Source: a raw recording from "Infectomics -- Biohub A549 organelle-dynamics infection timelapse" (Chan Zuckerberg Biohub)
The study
The archive follows organelle reporters in live A549 human lung adenocarcinoma cells on Mantis, a correlative label-free and light-sheet microscope. With this marker it filmed uninfected controls (12 fields), Zika virus at MOI 5 (6 fields) and Dengue virus at MOI 5 (12 fields).

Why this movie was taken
It is one of the Zika fields, part of a systematic collection and not chosen for what it shows, so it may be uneventful. Top panel: fluorescence, green = G3BP1, a cytosolic protein that gathers in stress granules when these form. A viral sensor (magenta) is listed, but this well shows only background there, so no channel reports which cells are infected. Bottom panel: label-free phase of the same field, one plane. 44 frames, 27.6 min apart, from 4 h to 23.8 h after infection, taking the archive's 'hours post perturbation' as the first frame; virus was added before filming. 0.183 µm per pixel. Fluorescence is a projection that may not span the cells' whole depth, shown at gamma 0.7 with fixed contrast; the brightest parts can saturate. Bleaching, drift and focus are uncorrected. Fields of one well may overlap and are not independent replicates.

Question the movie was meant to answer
Does the distribution of G3BP1, or the cells' shape and behaviour, change over these hours in a Zika-exposed culture, and if so when and in which cells?

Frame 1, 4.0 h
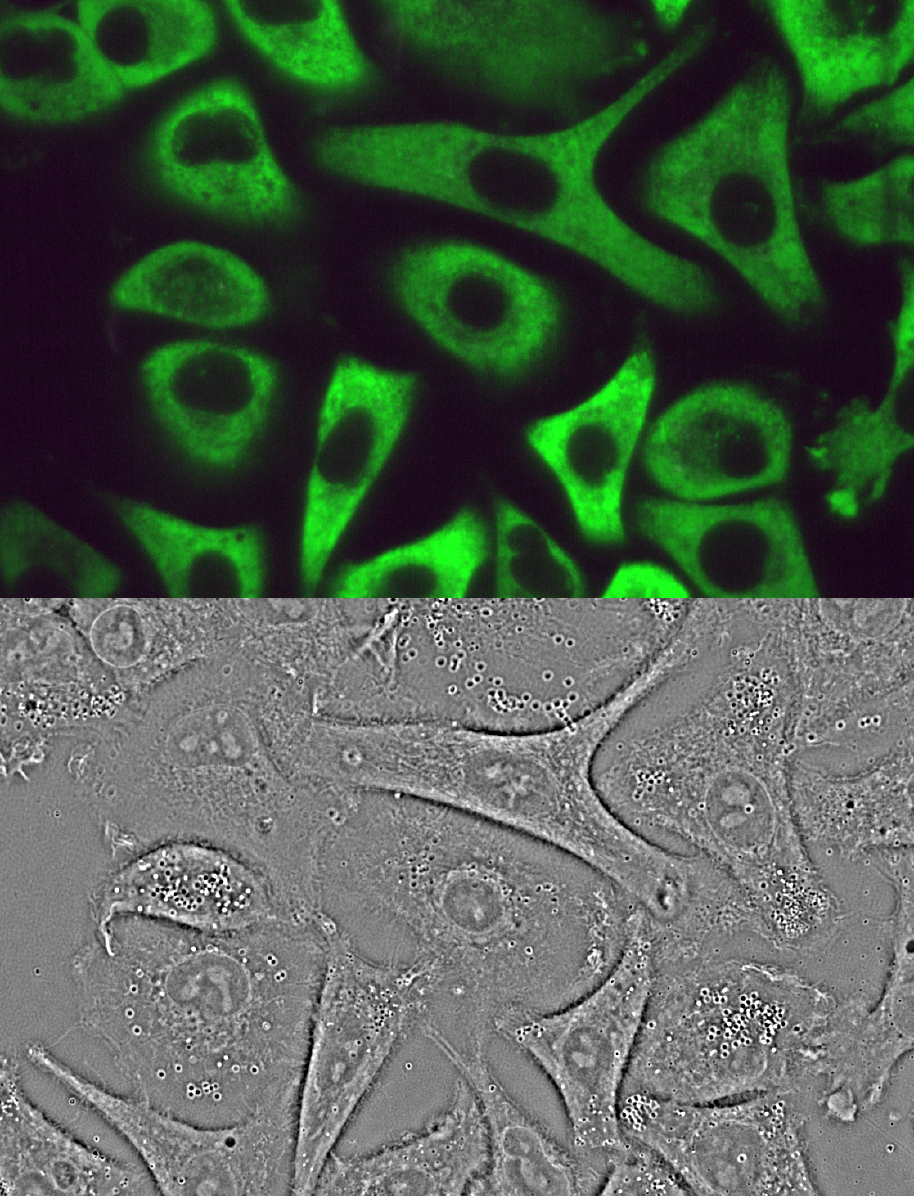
These A549 lung epithelial cells carry tagged G3BP1, an RNA-binding protein that normally sits dispersed in the cytosol. In other work, when stress kinases such as PKR phosphorylate eIF2α and translation initiation stalls, mRNAs released from ribosomes bind G3BP1 and condense with it into stress granules within minutes to an hour. Zika puts this pathway under tension: its double-stranded RNA can activate PKR, yet flaviviruses are reported to restrain granule assembly and draw G3BP1 toward viral RNA. The movie asks which outcome, if either, appears as infection proceeds.

At 4 h the cells look unstressed by this measure. G3BP1 fills the cytoplasm almost evenly and is excluded from the nuclei, with no clear bright granules even in the close-up. Its level differs greatly between neighbours, probably from unequal reporter expression and cell thickness; the broad, flat margins seen in phase hardly register in fluorescence. The cells are adherent, some spread and others spindle-shaped or branched, with intact nuclei and distinct nucleoli. Several hold clusters of refractile droplets or vesicles, probably lipid droplets or endolysosomes. Any virus that has entered is probably only beginning translation and replication, and nothing here identifies infected cells.

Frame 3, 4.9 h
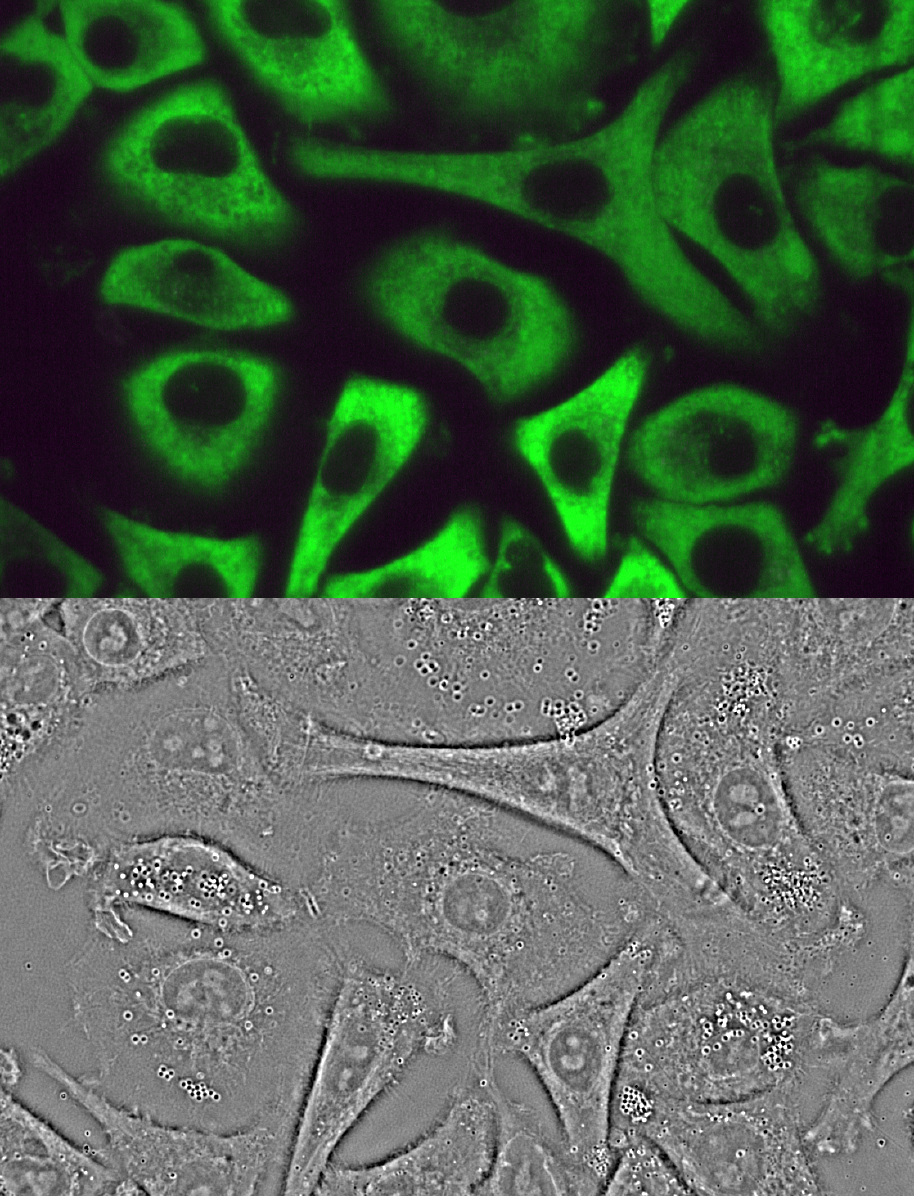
The cells are crawling and remodelling their adhesions, while G3BP1 stays dispersed. The large branched cell shows this best: its long arm narrows to a thin tail as its nucleus and cytoplasm shift away from that end, and its other side closes the gap to the neighbouring triangular cell. Actomyosin contraction probably draws the cell body forward while the tail stays anchored. The central cell changes shape more gradually, its G3BP1-filled cytoplasm spreading toward the spindle-shaped neighbour below as its lower margin becomes concave in phase.

G3BP1 follows these shape changes as a soluble protein would, refilling the cytoplasm without forming persistent bright granules. The small dark holes in some cells are probably vesicles or lipid droplets that exclude it. Translation therefore shows no sign of a stall strong enough to assemble visible granules, though this cannot separate uninfected cells from early or granule-suppressing infection. Such motility is ordinary for sparse A549 cells and need not involve Zika.

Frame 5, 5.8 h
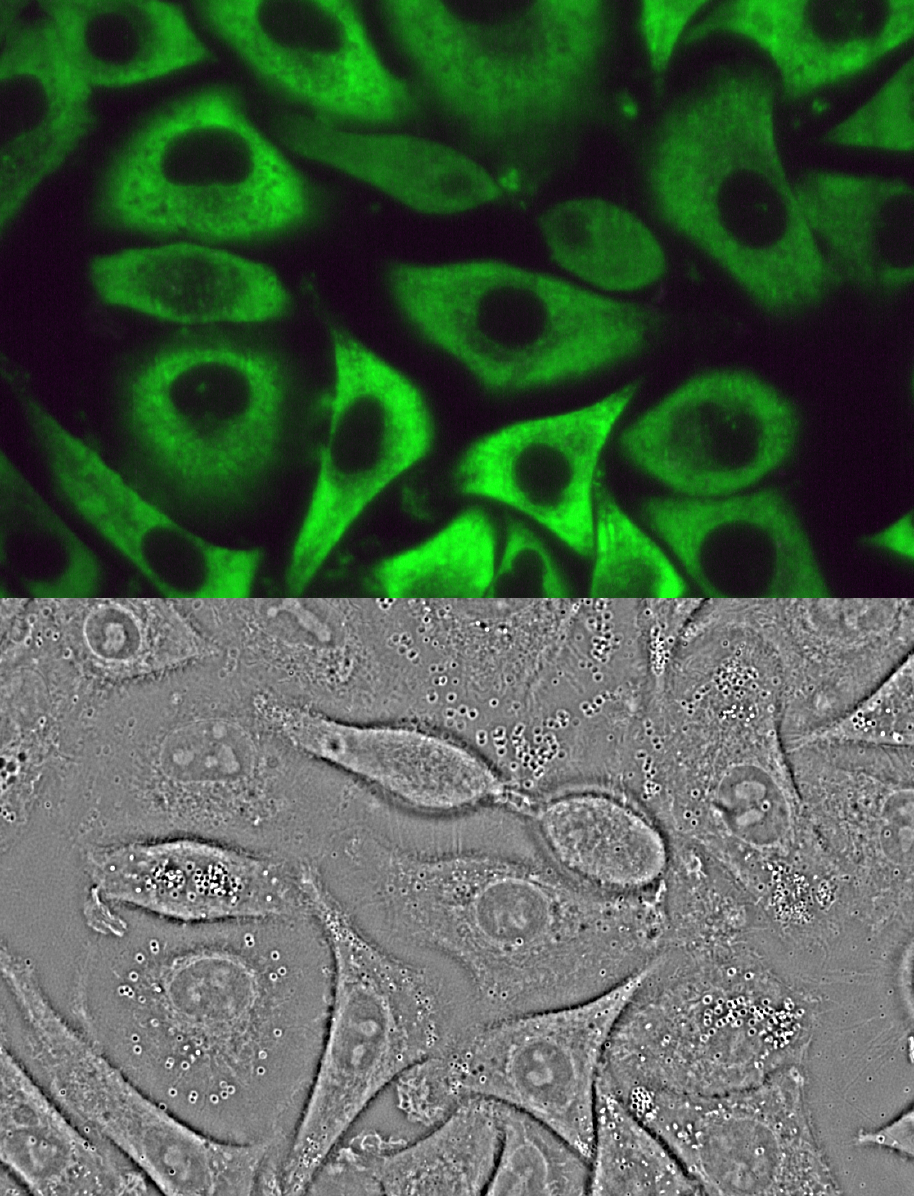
The branched cell has divided. By 5.4 h it has pulled its cytoplasm into a thick, partly rounded body, leaving one thin tail attached. G3BP1 now fills the former nuclear area, as expected once the nuclear envelope breaks down. By 5.8 h two daughters sit on either side of a narrow connection, probably the intercellular bridge. Each has a small region of weaker G3BP1, consistent with a nucleus reforming and excluding it again. One daughter extends along the old tail, whose retained adhesions probably guided its respreading. The arm-thinning I attributed to crawling may therefore have been partly pre-mitotic retraction.

The bright specks beside the connection were already present before the daughters separated and look like membrane fragments or blebs, not stress granules. Elsewhere the spindle-shaped and triangular cells extend new processes while G3BP1 stays diffuse. This cell could complete division in the exposed culture, but that does not show whether it was infected.

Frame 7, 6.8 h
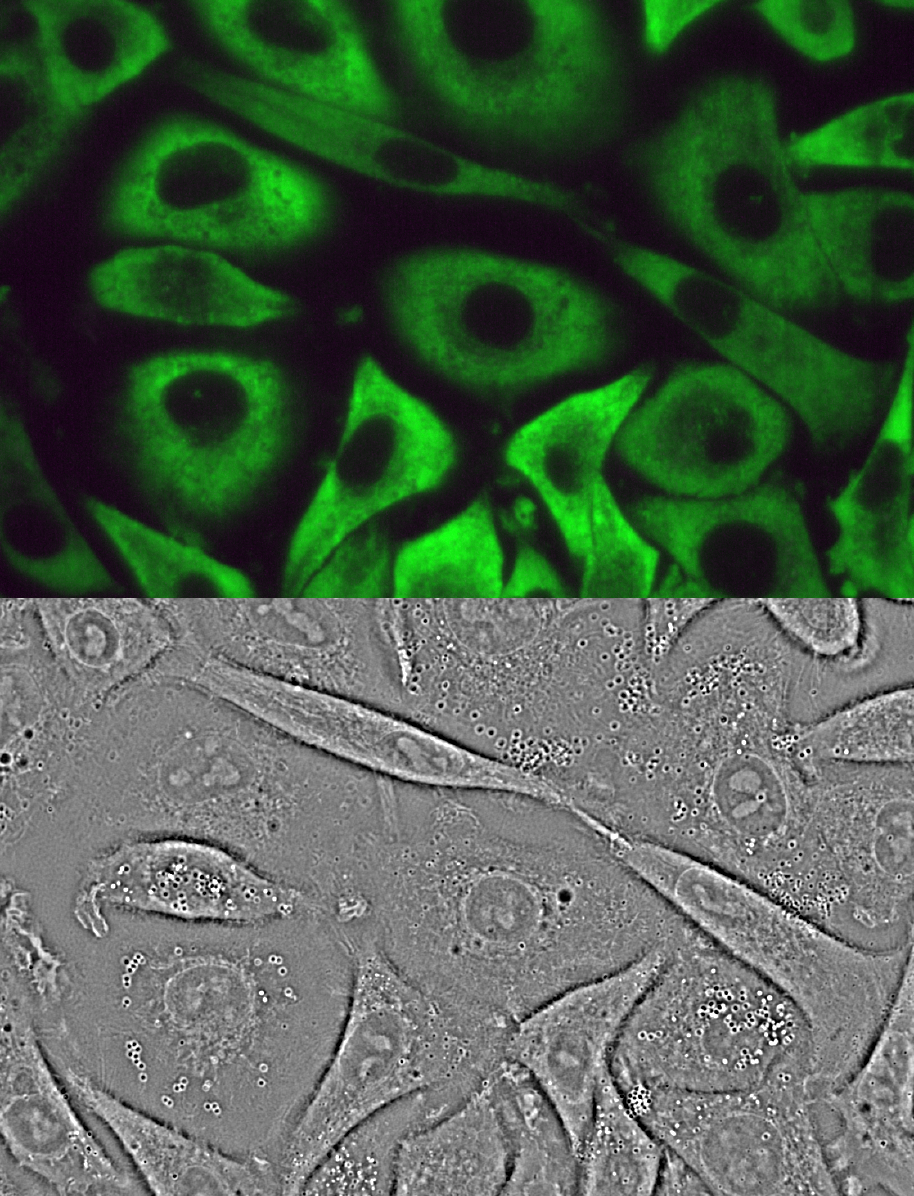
The two daughters are leaving mitosis and returning to an adherent, migratory state. By 6.3 h both have changed from compact ovals into spindles, and by 6.8 h they point away from each other. The daughter farther from the old tail spreads a broad, flat front, probably by actin-driven protrusion and new adhesions. Their larger, sharper G3BP1-poor nuclei support the nuclear reformation inferred earlier. A thin strand still joins them in phase, so abscission may be incomplete, although it could also be a retraction fibre.

Two more cells, at the upper right edge, also pass through rounding. The upper one is spread around an intact nucleus at 5.8 h; by 6.3 h it is compact with retraction fibres and its lower neighbour is a blebbing ball. By 6.8 h both show new G3BP1-poor regions and the lower one has respread. This probably reflects mitosis, with any sister cells beyond the field.

The spindle-shaped cell withdraws its long upper process mainly after 6.3 h, leaving a small remnant near its former tip, consistent with adhesion release and membrane left behind. The triangular cell also draws in one arm.

G3BP1 remains diffuse through this remodelling. The few faint specks over some nuclei, including the droplet-rich cell's, were there earlier and do not grow into cytoplasmic granules. There is still no visible sign of a stress-granule response, whichever cells are infected.

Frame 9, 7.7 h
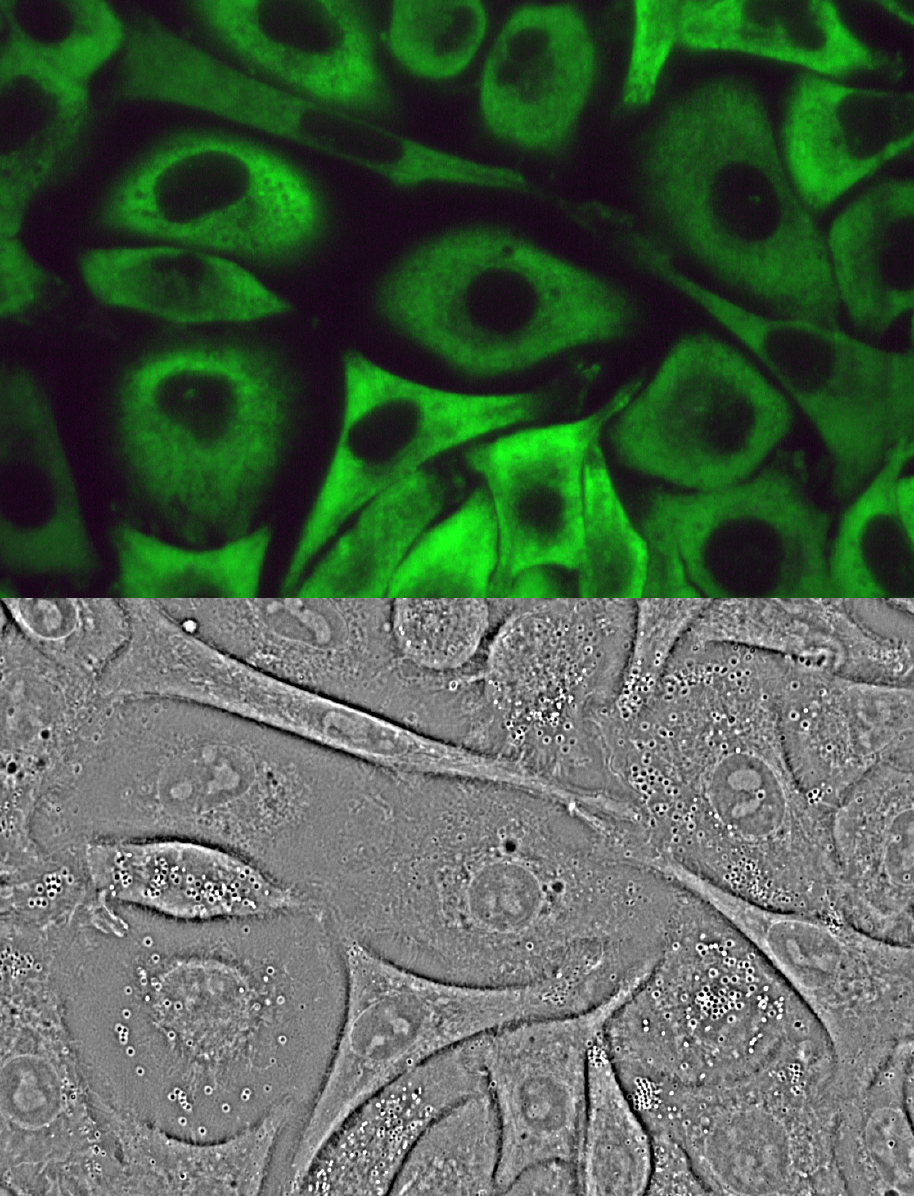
The large flat cell at the upper edge has gone through mitosis in under an hour. It is still spread around an intact, G3BP1-excluding nucleus at 6.8 h. By 7.2 h it has rounded up, probably by adhesion disassembly and cortical actomyosin tension, leaving radiating retraction fibres anchored to the substrate. G3BP1 fills the rounded body, consistent with nuclear envelope breakdown. By 7.7 h two rounded daughters lie side by side, and most of the visible droplets are in one of them, though a single phase plane may miss others. Another completed division shows that cells in this exposed culture still cycle, without revealing whether this one is infected. The two cells at the upper right edge meanwhile flatten around large, lobed nuclei, as expected soon after mitosis.

The earlier daughters move farther apart and their link thins to a frayed strand; severing is likely but not resolved. The spindle-shaped cell, now triangular, drives a tapering protrusion with a ruffled tip along the central cell's margin.

G3BP1 stays diffuse. Dark holes beside the central nucleus match vesicles in phase, supporting exclusion by organelles rather than granule formation.

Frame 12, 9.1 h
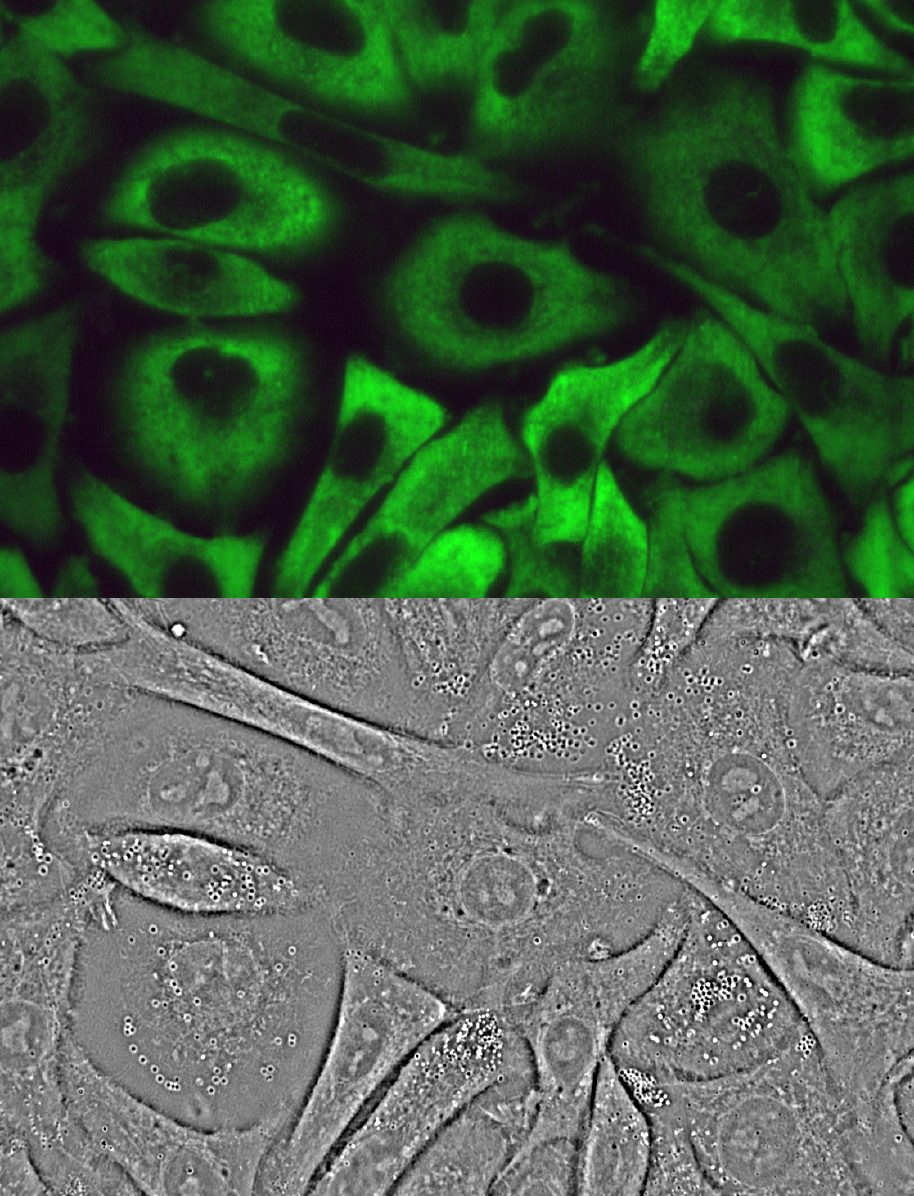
The upper-edge daughters are completing mitotic exit by respreading. By 8.1 h the droplet-rich daughter has rebuilt a nucleus that excludes G3BP1, and by 9.1 h that nucleus is constricted in the middle, with distinct nucleoli. Its cytoplasm flattens and its droplets disperse, while the sister also flattens around a G3BP1-poor nucleus and shows some droplets, supporting the earlier single-plane caution. The spindle-shaped daughters of the first division now have clearly separated tips, so abscission is probably complete.

The triangular cell abandons its long protrusion abruptly: the arm persists until 8.6 h, then collapses by 9.1 h, consistent with adhesion release and actomyosin recoil. The droplet-rich cell below advances into the vacated space with its droplets gathered toward the front, while the brightly expressing branched cell broadens its arm. Contact between these cells may have prompted the retraction, but the order alone cannot show that.

G3BP1 refills each new shape without persistent cytoplasmic granules, so at 9.1 h there is still no visible stress-granule response.

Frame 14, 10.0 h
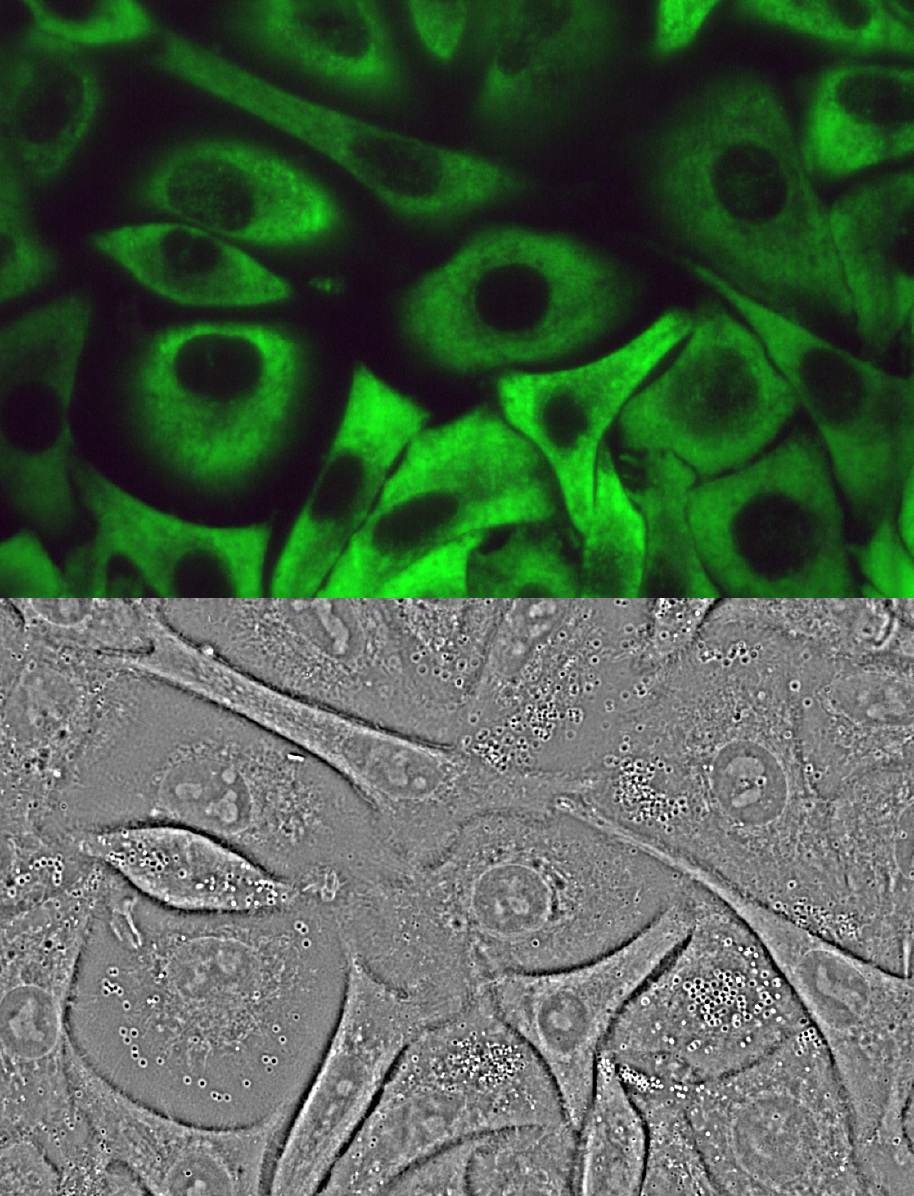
The cells are still trading space through migration, and G3BP1 stays soluble. The droplet-rich cell changes from a narrow wedge into a broad fan, and its nucleus advances behind the droplet cluster, consistent with actin-driven spreading at the front while the cytoskeleton moves the nucleus forward. Its triangular neighbour keeps a pointed tip, but its nucleus shifts back toward the opposite end, so that cell is probably still withdrawing. The brightly expressing branched cell pulls its blocky body into a three-armed shape with concave edges, as expected when cortical tension acts between a few anchored tips. The spindle-shaped daughter near the top also moves its nucleus toward its leading end.

A small G3BP1-containing fragment near the fusiform cell's tip lies outside the main cytoplasm and matches a bleb-like cluster in phase, so it is probably shed or retracting membrane rather than a stress granule. The upper cells' dimmer, hazier G3BP1 probably reflects focus, since phase still shows distinct nuclei. There is still no visible granule response.

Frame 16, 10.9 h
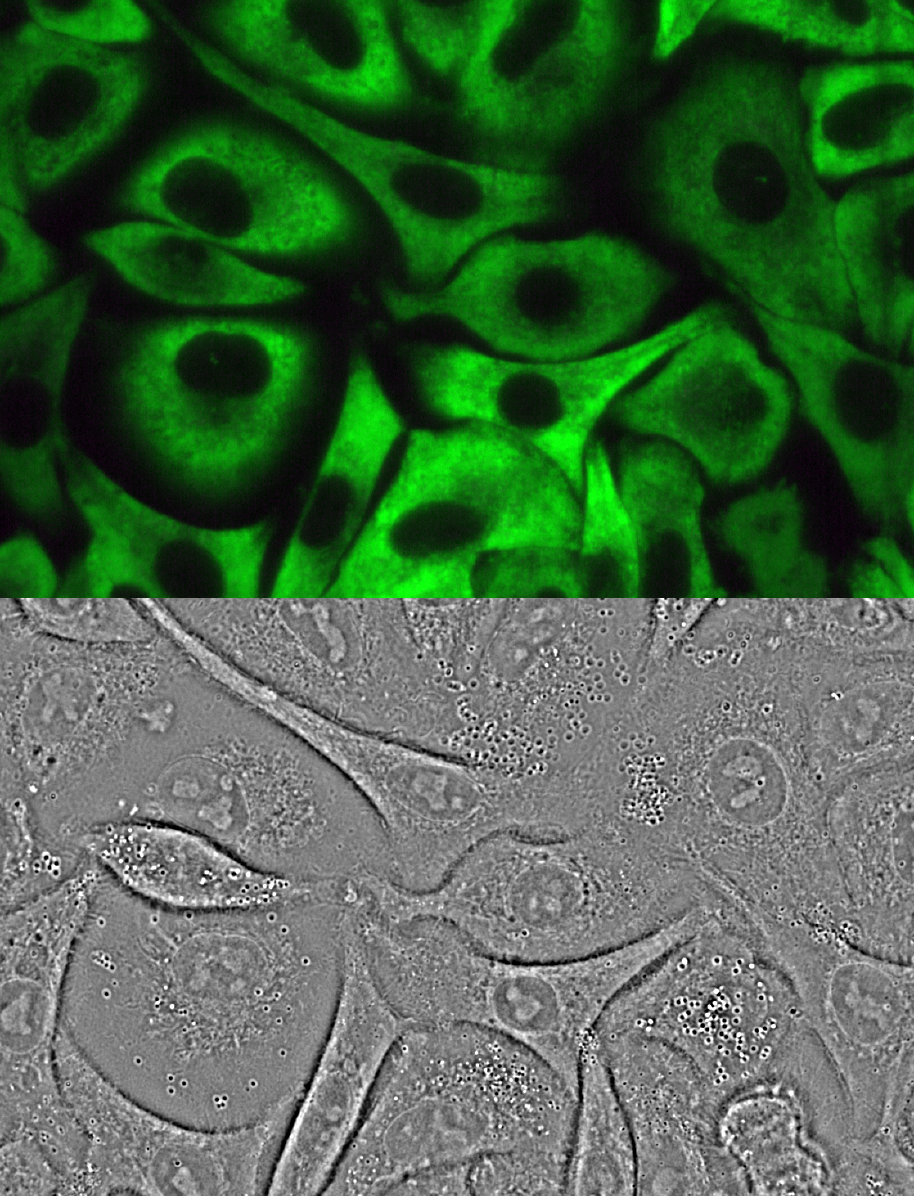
The flat, droplet-poor cell at the lower right has rounded up, probably for mitosis. At 10.4 h it is still spread, but its nuclear exclusion of G3BP1 is blurring. By 10.9 h it is compact, waisted and blebbing in phase, with only a small G3BP1-poor patch left. This fits nuclear envelope breakdown followed by early cytokinesis, with cortical blebs as the ring contracts. Blebbing could also mean apoptosis; whether two daughters respread will decide. Its dimness may reflect height above the focal plane.

The brightly expressing branched cell advances a broad front toward the fusiform cells, while the central cell narrows into a body with a tethered neck, probably by contraction against a remaining adhesion. The long-tailed cell at the right withdraws its tail mostly after 10.4 h.

The upper cells' G3BP1 has sharpened again, supporting the focus explanation. G3BP1 stays diffuse in cytoplasm; tiny specks within two nuclei are not cytoplasmic stress granules.

